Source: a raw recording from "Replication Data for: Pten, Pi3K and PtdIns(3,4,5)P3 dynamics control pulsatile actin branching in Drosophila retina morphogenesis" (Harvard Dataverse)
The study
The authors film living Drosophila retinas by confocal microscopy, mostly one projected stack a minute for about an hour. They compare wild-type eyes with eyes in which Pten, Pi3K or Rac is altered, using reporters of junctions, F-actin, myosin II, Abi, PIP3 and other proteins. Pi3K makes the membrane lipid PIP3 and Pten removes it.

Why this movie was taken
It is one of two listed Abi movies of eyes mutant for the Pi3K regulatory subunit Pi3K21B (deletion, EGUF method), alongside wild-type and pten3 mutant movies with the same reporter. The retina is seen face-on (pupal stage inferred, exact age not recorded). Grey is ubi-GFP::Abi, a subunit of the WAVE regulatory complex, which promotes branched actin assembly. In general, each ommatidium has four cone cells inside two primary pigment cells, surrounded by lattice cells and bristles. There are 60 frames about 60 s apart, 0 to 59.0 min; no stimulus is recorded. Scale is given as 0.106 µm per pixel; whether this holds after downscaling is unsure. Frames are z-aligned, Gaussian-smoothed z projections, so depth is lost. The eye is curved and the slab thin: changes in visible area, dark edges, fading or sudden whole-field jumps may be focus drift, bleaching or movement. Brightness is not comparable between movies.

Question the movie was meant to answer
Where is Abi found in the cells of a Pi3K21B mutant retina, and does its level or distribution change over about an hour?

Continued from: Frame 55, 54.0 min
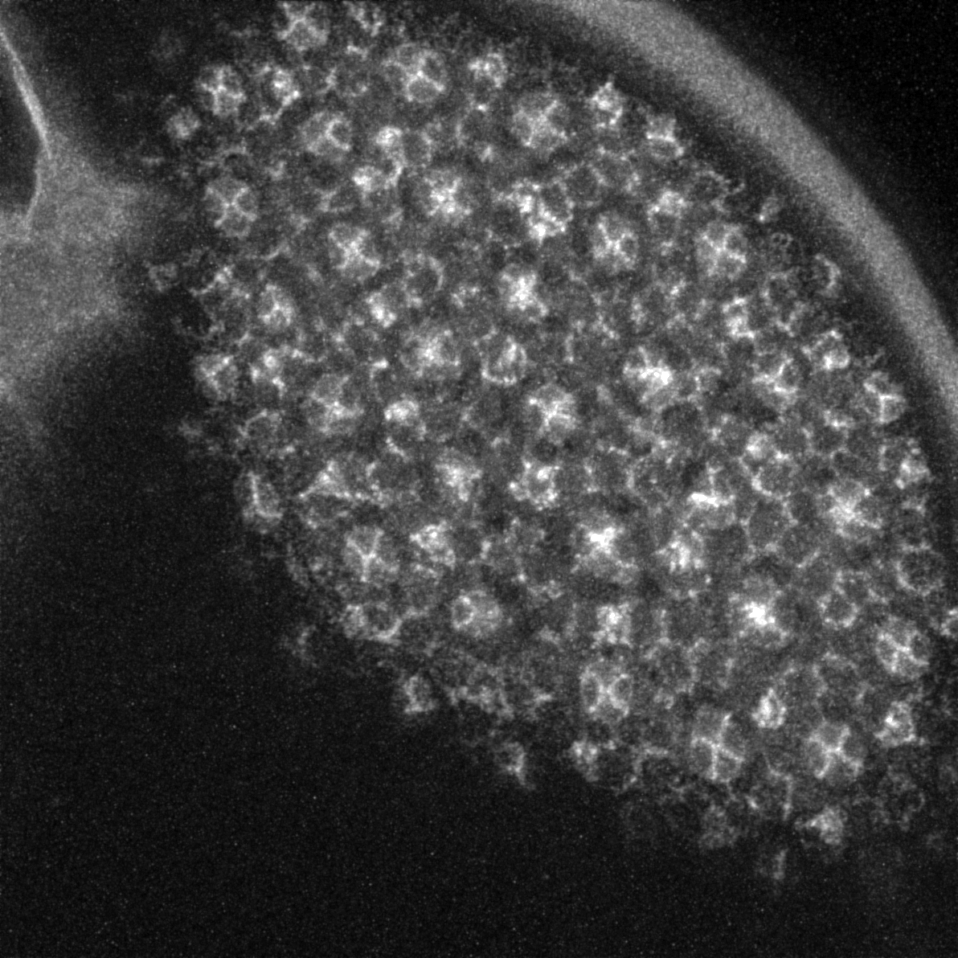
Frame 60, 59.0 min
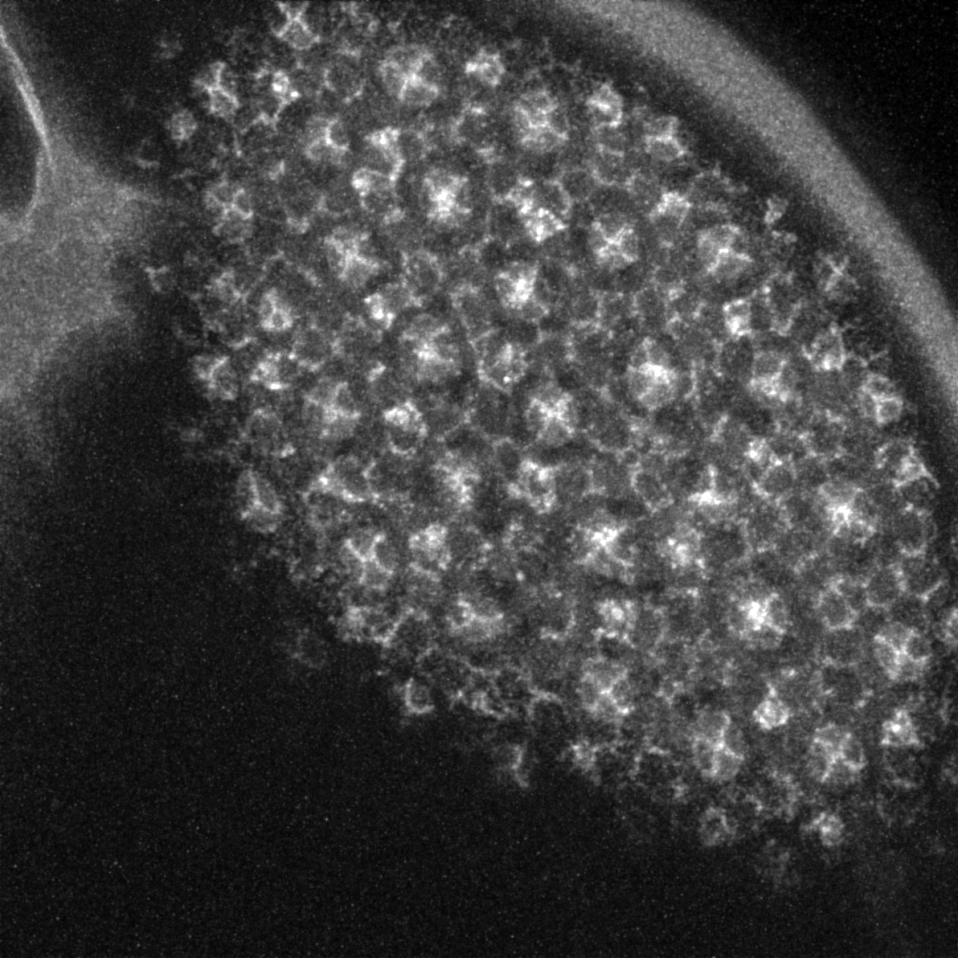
The mutant retina ends the hour with Abi still concentrated at cone-cell contacts and its ommatidia in the same arrangement. At the rim, one small group shows Abi as an open arc at 54 min, a nearly closed outline by 56 min and a small X from 57 to 59 min. It is probably a cone-cell group entering the slab as the eye tilts, since cells along the opposite edge fade. A larger cluster farther inside keeps alternating between a compact patch and a branched figure with a rounded outline.

Between clusters, Abi on thin outlines still breaks up and re-forms, and the straight contact toward the rim, though beaded, is marked to the end. Over the hour, Abi signal falls by about a quarter in mid-retina and a third away from the rim, but hardly at all near it, while contacts stay at least as bright relative to cytoplasm as at the start. Bleaching and tilt explain this better than Abi leaving membranes. Full Pi3K21B function is evidently not needed for this membrane enrichment, probably because residual PIP3, Rac or junctional proteins suffice. Whether WAVE is less active cannot be judged here.

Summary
Retinal cells shape their contacts by balancing myosin-driven contraction against branched actin, which Rac-activated WAVE promotes. GFP::Abi shows where this complex sits, not how active it is. In this Pi3K21B mutant, Abi is concentrated from 0 min in clusters at ommatidial centres, with weaker, patchy Abi on surrounding outlines and a diffuse cytoplasmic pool. Several clusters resolve into crossed contacts inside rounded outlines, identifying them as probable cone-cell quartets. These contacts sharpen and blur without synchrony through 59 min, while clusters keep their places and no neighbour exchange is clear.

Between quartets, Abi repeatedly breaks into spots and re-forms. One straight contact nevertheless stayed marked for the whole hour, dimming at about 24 to 29 min and again after 50 min without being lost. Small groups, probably bristles, kept their outlines while bright spots on them shifted. This fits local WAVE binding and release around a steady pattern, although noise and depth contribute. Cells entering along the rim from the first minutes, while others fade opposite, are better explained by a shifting, curved eye.

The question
The movie answers this partly. Abi's location is fairly clear: it is enriched at probable cone-cell contacts, in small groups that may be bristles, and more weakly along surrounding cell outlines. This distribution persists from 0 to 59 min. Local patches change within minutes, but the pattern stays recognizable. Total signal falls smoothly, by about a quarter in mid-retina and a third away from the rim, yet is unchanged near the rim; relative to cytoplasm, contacts are no weaker. Bleaching and tilt are the likely causes, so a true change in Abi level is unresolved.

One wild-type movie, one pten3 movie and the second Pi3K21B movie show Abi in the same kinds of places. The fine pattern also loses resemblance to itself at a similar rate in this mutant and wild type (correlation 0.78 in both after 1 min, 0.57 and 0.60 after 10 min), so the flicker is not specific to the mutant. Ommatidia lie roughly 10 to 20% closer together in the two Pi3K21B movies than in that wild-type movie, if the scales match, as expected from Pi3K's known role in growth. With few eyes of unmatched age, and brightness not comparable, no effect on Abi's level or dynamics can be assigned.

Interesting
1. Abi often looks stronger on contacts inside quartets than on their outer outline (46 and 59 min). In other work, contacts between cone cells carry N-cadherin as well as E-cadherin and have the least myosin II, whereas their contacts with pigment cells accumulate it (PMC5443664), so adhesion type might favour WAVE where contraction is low. Depth may matter, since some wild-type quartets show outer outlines clearly. Confidence is moderate for the pattern, low for the cause. Image Abi with both cadherins in full stacks, then remove N-cadherin from cone cells.

2. A straight contact between surrounding cells held Abi for all 59 min, while many neighbouring outlines flickered. WAVE occupancy may rise and fall on a junction that itself persists. Confidence is high for persistence, low for the cause of the dips, from one contact. Track Abi, F-actin and myosin II with a junction marker, and use FRAP to measure exchange.

3. One group away from the rim showed three arms rather than four from about 8 to 54 min, as if it had three cone cells. Confidence is moderate for the shape, low for cell number or any link to Pi3K21B. Count cone cells with a nuclear marker in mutant and wild-type eyes.

